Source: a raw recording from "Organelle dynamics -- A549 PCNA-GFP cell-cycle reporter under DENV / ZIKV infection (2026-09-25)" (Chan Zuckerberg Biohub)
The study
The archive films live A549 human lung adenocarcinoma cells, endogenously tagged with PCNA-GFP, in 3D on the mantis correlative label-free and light-sheet microscope. Cells (70,000 seeded per well) are uninfected or infected with Dengue or Zika virus at MOI 5, with 33 fields per condition, one well each.

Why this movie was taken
It is one field of the uninfected control well, C2, for comparison with wells C3 (Dengue) and C4 (Zika). It was not chosen for what it shows and may be uneventful. Left: PCNA-GFP fluorescence (white), a reporter of DNA replication foci in S phase. Right: label-free phase of the same field, one plane. 91 frames, 30 min apart, from 3 to 48 h after the other wells were infected; 0.227 µm per pixel. Fluorescence is a projection that may not span the cells' whole depth, reduced in size and shown with gamma 0.55 and fixed contrast; the brightest parts can saturate. Bleaching, drift and focus are uncorrected. Predicted nucleus and membrane channels are not shown. Fields of one well can overlap, so they are not independent replicates.

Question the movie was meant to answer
How do the PCNA signal, cell cycle and cell appearance behave over about two days without virus?

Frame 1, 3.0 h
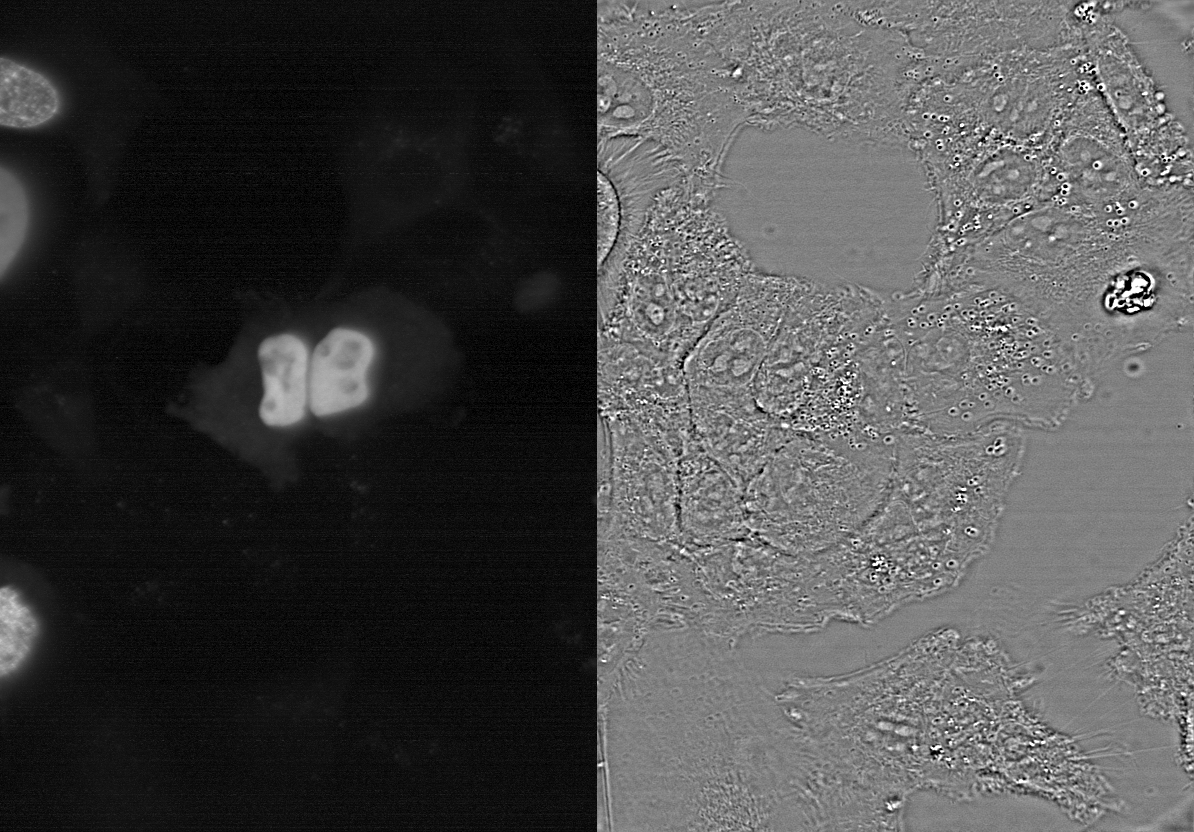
These are A549 cells, lung adenocarcinoma cells that crawl, attach to one another and divide on the substrate. PCNA is the ring-shaped clamp that holds polymerases on DNA. It is normally diffuse in the nucleus in G1 and G2, gathers into replication foci in S phase, and spreads through the cell when the nuclear envelope breaks down. This uninfected well should show how that cycle runs without Dengue or Zika virus.

The culture is spread and asynchronous, with open gaps bordered by thin lamellae. Two closely apposed central nuclei hold PCNA evenly except in dark nucleoli, so neither is visibly replicating. They are probably recent daughters in G1, but G2 or a single binucleate cell is possible. Two nuclei at the left edge have speckled PCNA, consistent with S phase. Between them, a smooth signal coincides with a rounded cell trailing retraction fibres, probably a cell in mitosis, though the edge cuts it off.

Many nuclei with clear nucleoli in phase have little detectable PCNA-GFP, perhaps because tag expression is uneven or PCNA is low, so their cycle stage cannot be read. The faint patch over a refractile clump is probably autofluorescent debris. Many cells carry dark-rimmed vesicles, possibly lipid droplets or lamellar bodies.

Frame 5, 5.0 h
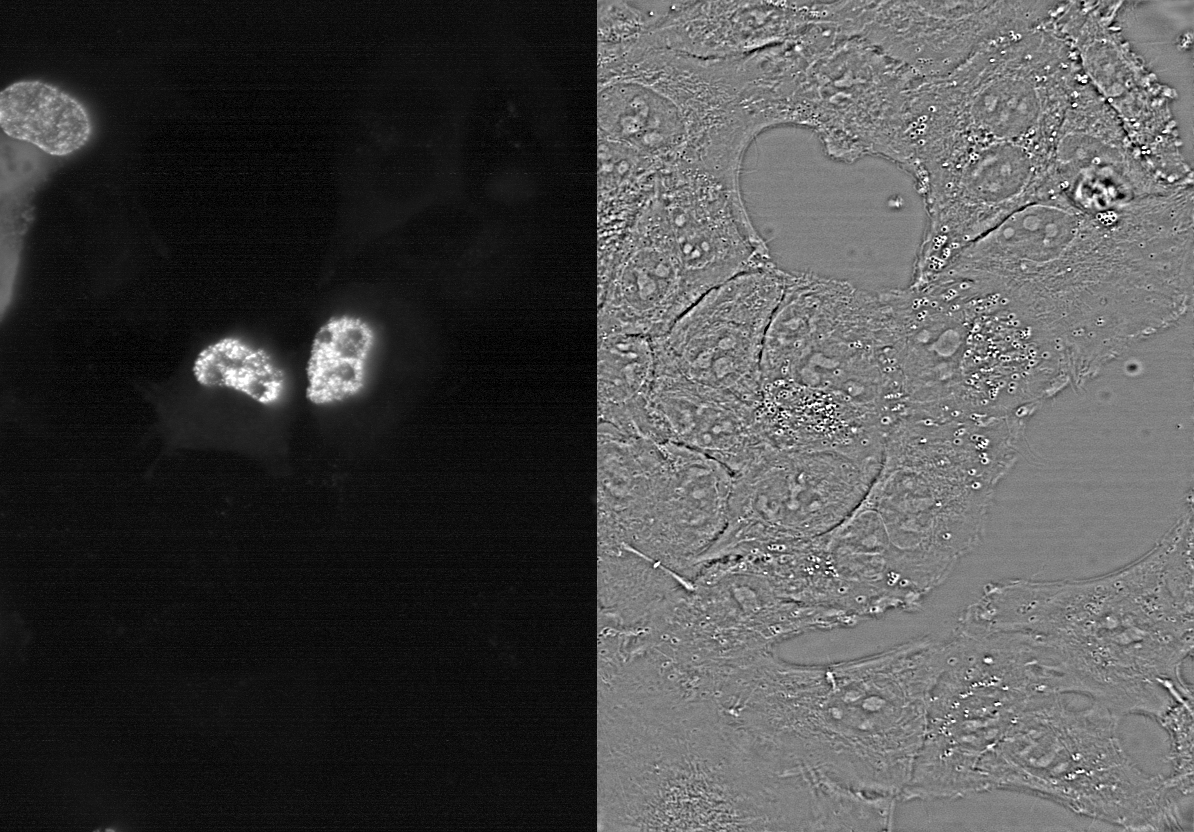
The two central cells cross from G1 into S phase about an hour apart. PCNA in the right-hand nucleus changes from even to densely punctate between 3.5 and 4.0 h, and the left one follows between 4.5 and 5.0 h. The clamp is probably being loaded at many newly fired origins. Foci fill the nucleoplasm but spare the nucleoli, as in early S phase. This onset rules out G2 for both nuclei. Their separation, each with its own faint cytoplasmic signal, argues against one binucleate cell and fits slightly unsynchronised sisters.

The rounded left-edge cell was in mitosis: by 3.5 h it is two blebbing daughters, and by 4.5 h the upper one shows a nucleus again as it spreads beside the replicating cell.

At the upper gap, a cell rounds up on retraction fibres with a metaphase-like plate at 4.0 h, and has flattened by 4.5 h, probably into two daughters. It shows no detectable PCNA-GFP, so a dim reporter does not mean a non-cycling cell. In some such neighbours the faint signal is weaker in the nucleus than in the cytoplasm, so it is probably autofluorescence in cells without the tag. The lower cells spread, narrowing the channel.

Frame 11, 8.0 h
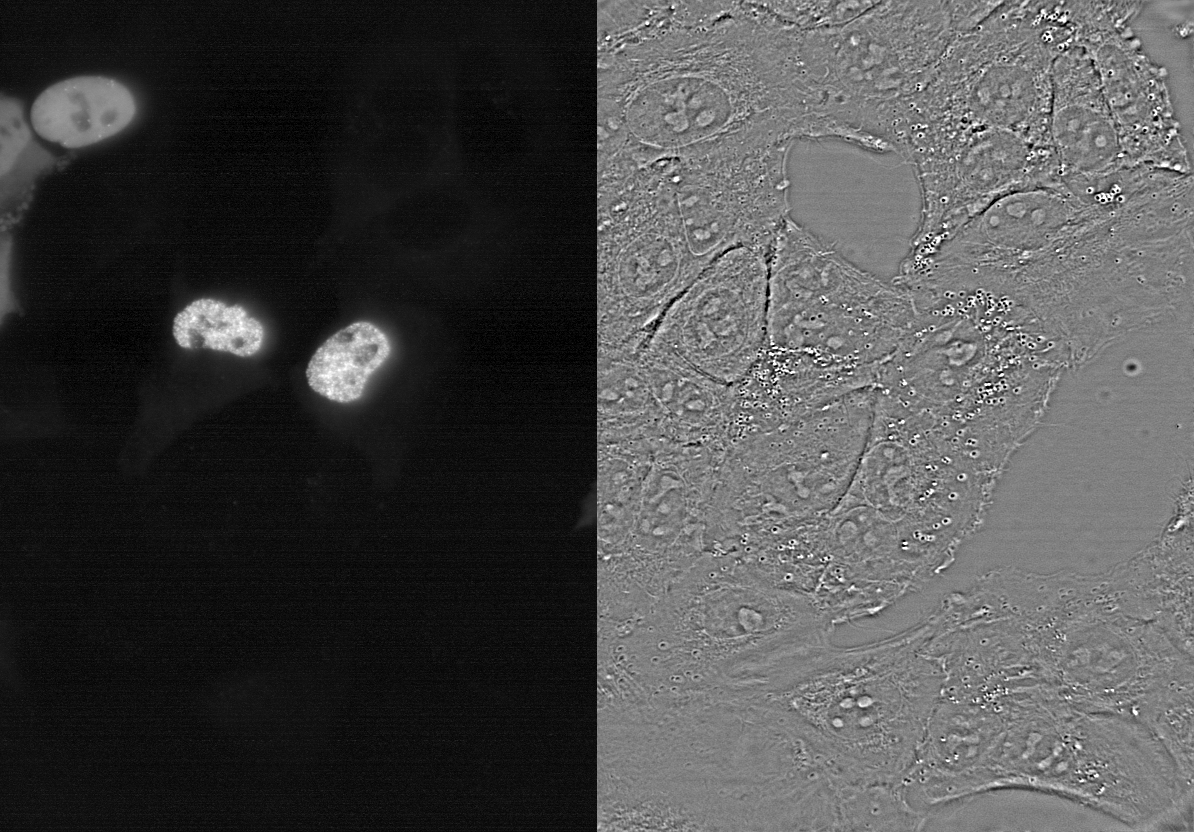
The left-edge nucleus finishes replicating its genome and enters G2. Its fine PCNA speckle gathers from about 6.0 h into fewer, larger foci, which are coarsest at 7.5 h. In other mammalian cells this marks late S phase, when heterochromatin replicates in clusters. By 8.0 h PCNA is almost even, with only a few tiny spots, so nearly all clamps have probably been unloaded as the last forks terminated. PCNA still stays inside an oval nucleus with clear nucleoli, so the envelope is intact and this is not mitosis.

The central sisters, which started later, remain in S phase. Their foci become finer and more densely packed, without late-S clusters, and the two cells drift apart.

Without detectable PCNA-GFP, a cell at the upper border rounds up at 6.0 h, is two rounded daughters at 6.5 h, and then flattens. The neighbours' spreading shrinks the upper gap. The refractile clump disappears by 6.5 h, consistent with loose debris.

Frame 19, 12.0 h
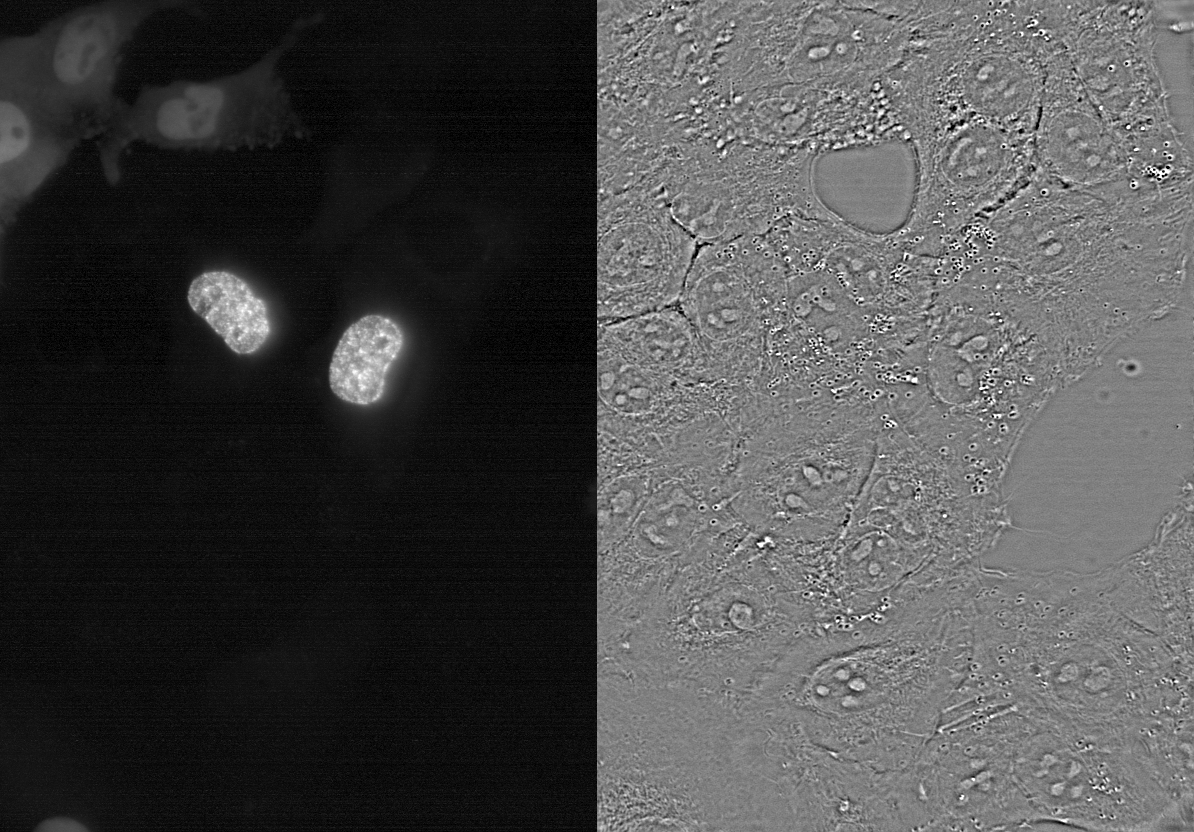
The left-edge cell that finished replicating completes G2 and divides, confirming the earlier G2 reading. PCNA is still confined to its oval nucleus at 9.5 h. By 10.0 h the cell is round with a plate-like chromosome band and PCNA fills it evenly, so the nuclear envelope has broken down. Two blebbing daughters are present at 10.5 h, putting G2 at roughly 2 h and division within about an hour. By 12.0 h the daughters have flattened and moved apart. Their nuclei show dark nucleoli and smooth PCNA above the cytoplasmic level, fitting rebuilt envelopes, resumed import and early G1. Each nucleus is dimmer than the mother's, probably because the PCNA is shared between two cells and part remains cytoplasmic.

The central sisters are still replicating 7 to 8 h after S onset. Their PCNA resolves into more distinct bright foci by 11.5 to 12.0 h, perhaps as mid-S gives way to later-replicating domains, but without clear late-S clusters.

Neighbours keep spreading, shrinking the upper gap and closing the lower channel.

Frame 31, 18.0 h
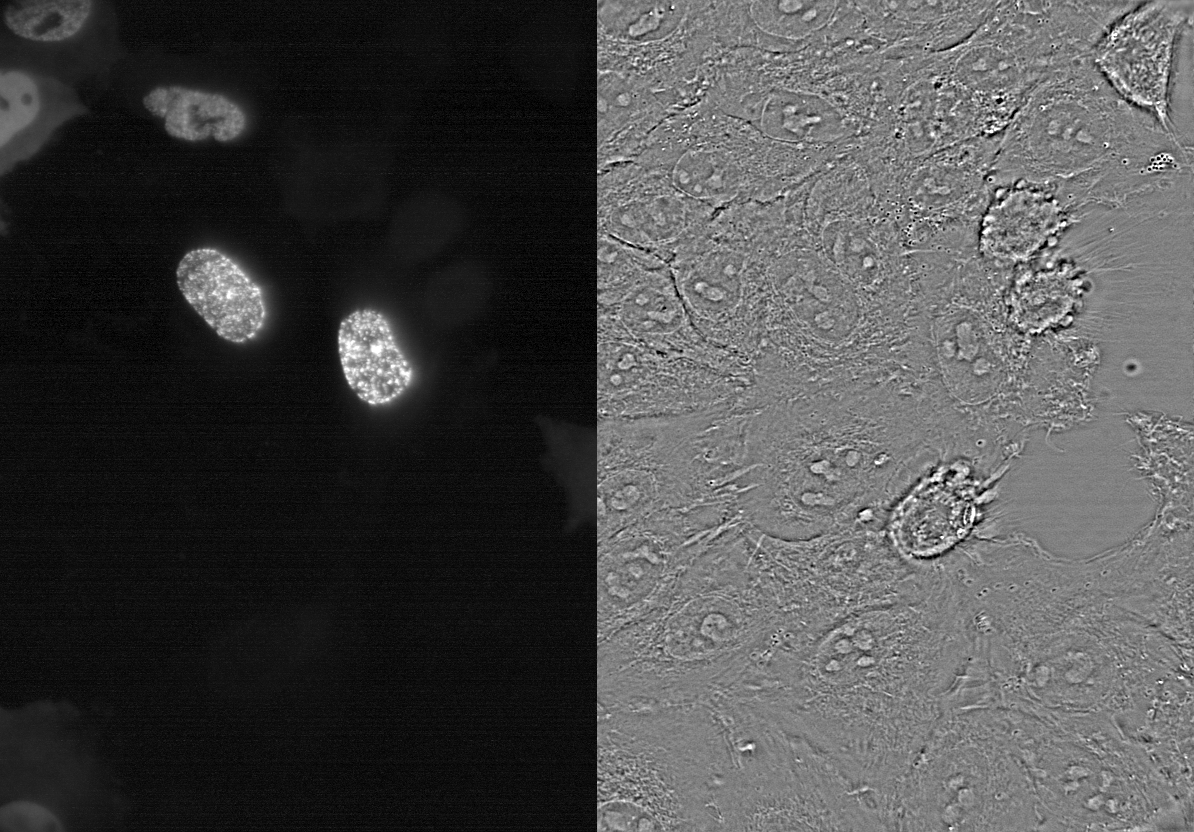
The central sisters reach late S phase in the order they entered it. In the right-hand nucleus PCNA gathers by 17.0 to 18.0 h into fewer, larger, brighter foci, some along the nuclear rim, fitting clustered replication of heterochromatin. The left nucleus lags, with coarser foci only beginning. Neither has finished after 13 to 14 h.

The two upper-left daughters born by 10.5 h both enter S phase between 14.0 and 14.5 h, ending a G1 of only about 4 h: PCNA turns from smooth to mottled while their cytoplasmic signal fades, probably as more clamp is imported and loaded. By contrast, the cell born at the left edge at 3.5 h keeps smooth nuclear PCNA, consistent with a long G1. One replicating nucleus tapers, and by 17.5 h its tip is a separate lobe with its own foci, probably pinched out by interphase deformation.

Beside the upper gap, a cell without clear reporter and with two apposed nuclei, probably binucleate, rounds up as one body at 14.0 h and splits into three blebbing cells by 14.5 h. This is a multipolar division; tetraploid cells can divide this way when extra centrosomes fail to cluster [PMC3208627]. The progeny flatten by 17.0 h, closing the gap. At 18.0 h a blebbing pair, new daughters of a cell round at 17.5 h, and a rounded, probably mitotic cell border the shrinking right-hand gap.

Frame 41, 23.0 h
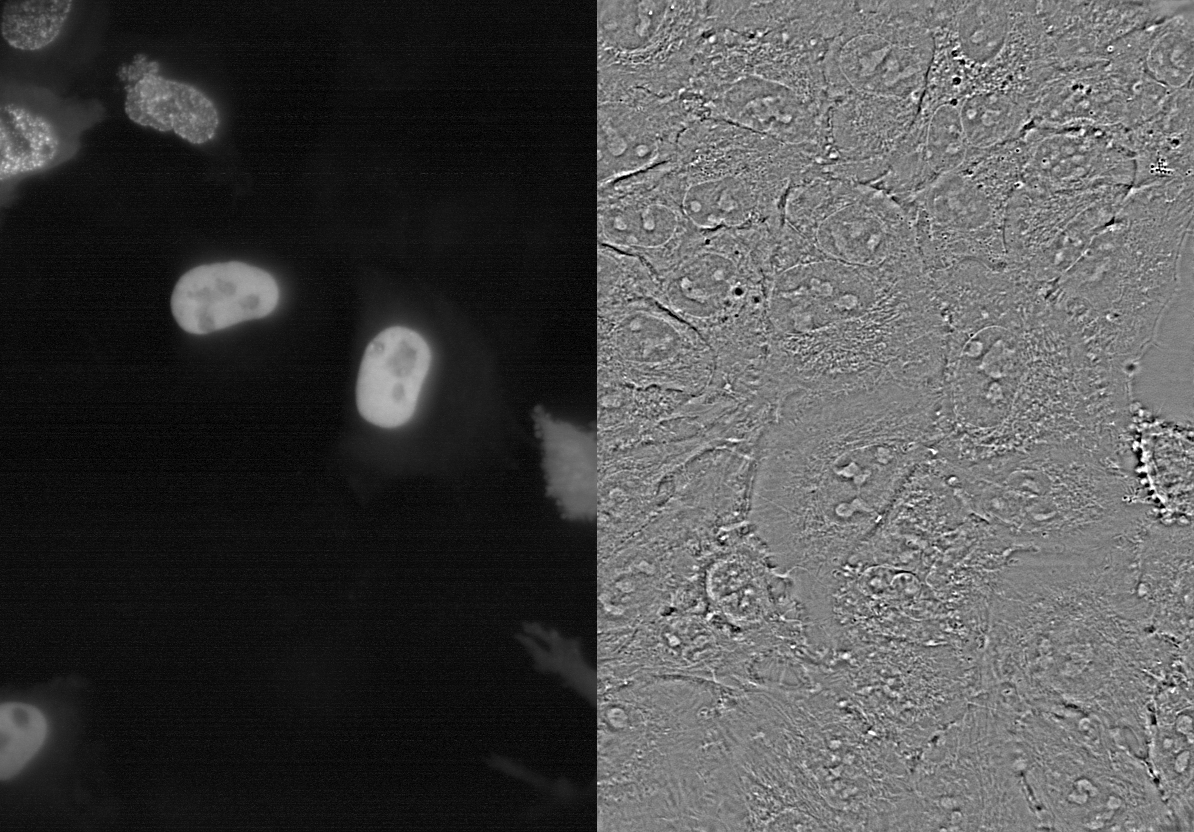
The central sisters finish replicating their genomes and enter G2, in the order they began S phase. In the right-hand nucleus PCNA foci are coarsest at 19.0 to 19.5 h, and by 20.5 h PCNA is nearly even outside dark nucleoli, as the last clamps are probably unloaded. The left follows between 21.0 and 21.5 h. Both S phases lasted about 16 h, far longer than the roughly 2 h of G2 in the left-edge cell. Both nuclei remain intact at 23.0 h, so neither has entered mitosis.

The third upper-left cell starts S phase by 22.5 to 23.0 h, when foci replace its smooth PCNA. Born at 3.5 h, it spent about 19 h in G1, against about 4 h for its two neighbours. The lobed neighbour keeps replicating, and the small lobes at one end hold foci too; as they appeared hours after mitosis, they are probably nuclear buds rather than whole chromosomes lost at division.

The reporter-positive cell at the right edge divides or nearly so: it is round with evenly spread PCNA at 22.5 h and blebbing at 23.0 h, consistent with mitotic exit. Cells without detectable reporter keep dividing. One near the upper right is spherical at 21.5 h and two blebbing halves at 22.0 h. Two lower cells round up at 22.0 h, opening a gap, and each appears as a pair at 22.5 h before respreading.

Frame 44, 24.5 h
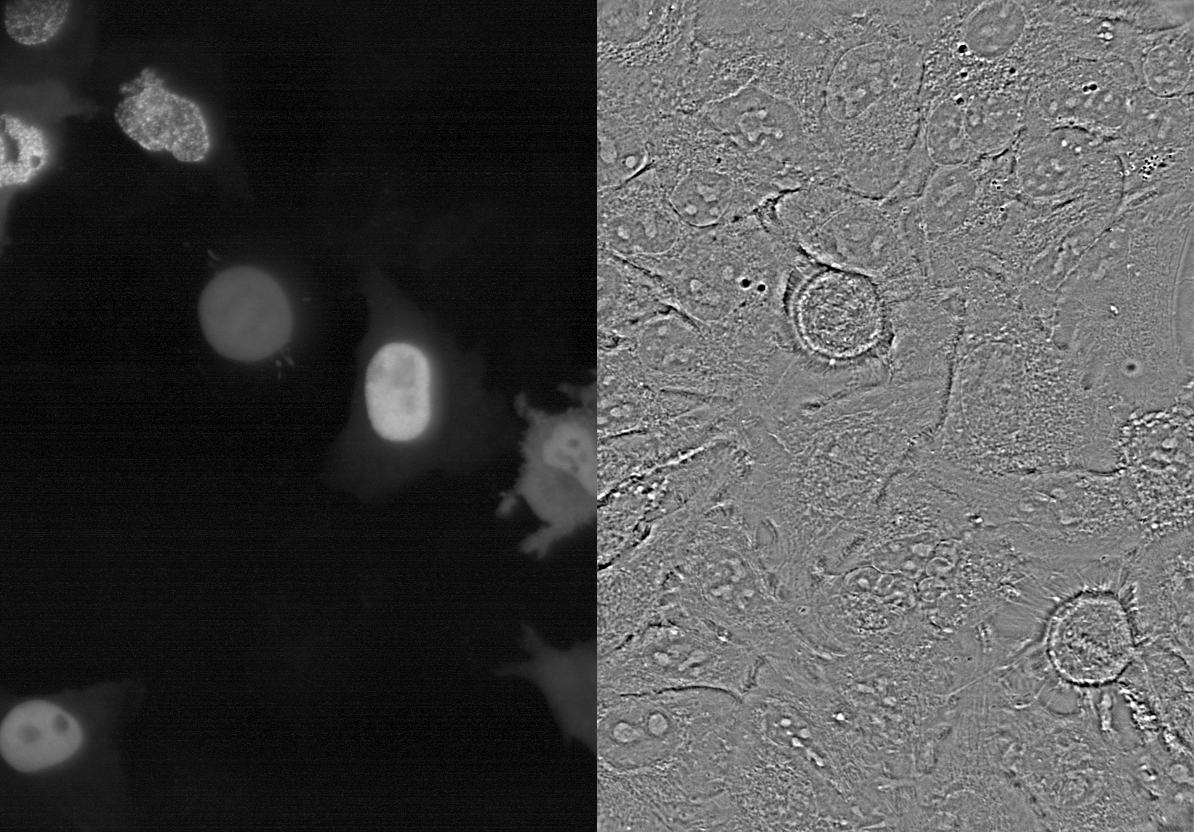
The left central sister enters mitosis between 24.0 and 24.5 h, overtaking the sister that finished replication first. At 24.0 h its nucleus is more compact, with blurred nucleoli, probably as prophase begins. By 24.5 h the cell is spherical, and PCNA fills it evenly and more dimly: the envelope has broken down and the nuclear pool is diluted into the cytoplasm. Small PCNA-containing remnants around it are probably cytoplasm left on retraction fibres. Its G2 lasted about 3 h. The right sister still confines PCNA to its nucleus after about 4 h of G2, but its nucleoli are fading, suggesting that it is nearing mitosis.

The right-edge cell completes mitotic exit: from 23.5 h it has a nucleus with PCNA above its cytoplasmic level, and it spreads as expected of a daughter in early G1.

The upper-left cells keep their replication foci. At lower right, a cell without detectable reporter rounds up on retraction fibres, probably in mitosis. Below the centre, several small, tightly packed nuclei lie where a cell rounded and blebbed at 21.0 to 21.5 h, possibly a lobed or micronucleated result of a faulty mitosis.

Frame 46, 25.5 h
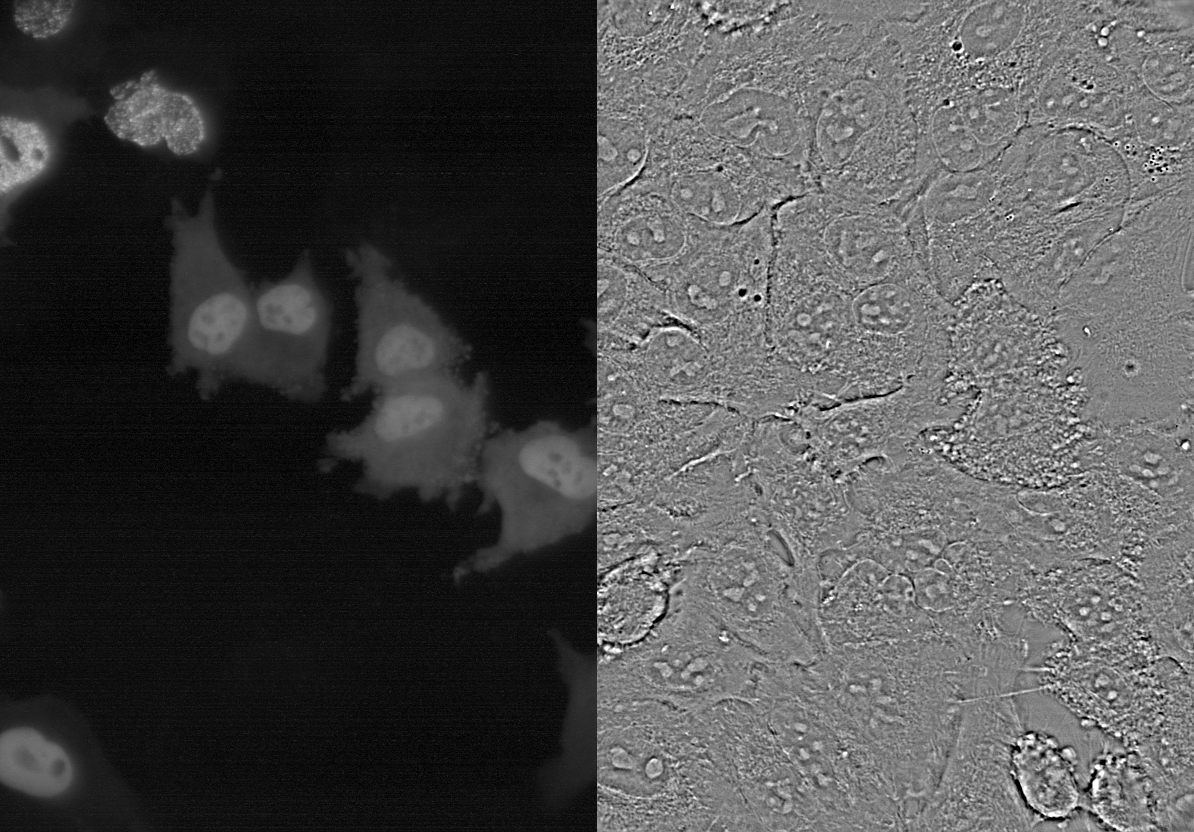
Both central sisters complete mitosis within about half an hour of each other, still nearly in step after a roughly 16 h S phase. The left cell, round at 24.5 h, is two spreading daughters by 25.0 h, with PCNA already above the cytoplasmic level in their nuclei. The right cell goes from an intact nucleus at 24.5 h to two joined halves at 25.0 h, so envelope breakdown, chromosome separation and furrowing all took under 30 min. PCNA fills those halves except for darker bands, probably condensed chromosomes. Its G2 lasted about 4 h.

By 25.5 h all four daughters have nuclear PCNA and dark nucleoli, as import resumes in rebuilt nuclei. The smooth signal and residual cytoplasmic PCNA fit early G1.

Among cells without detectable reporter, the rounded lower-right one divides by 25.0 h, and a second blebbing pair, probably new daughters, appears nearby at 25.5 h. A central cell, whose nucleoli had blurred at 24.5 h, contracts at 25.0 h and by 25.5 h is replaced by two nuclei with many small nucleoli, so it too has probably divided. A left-edge cell rounds up, possibly entering mitosis. The upper-left cells remain in S phase.

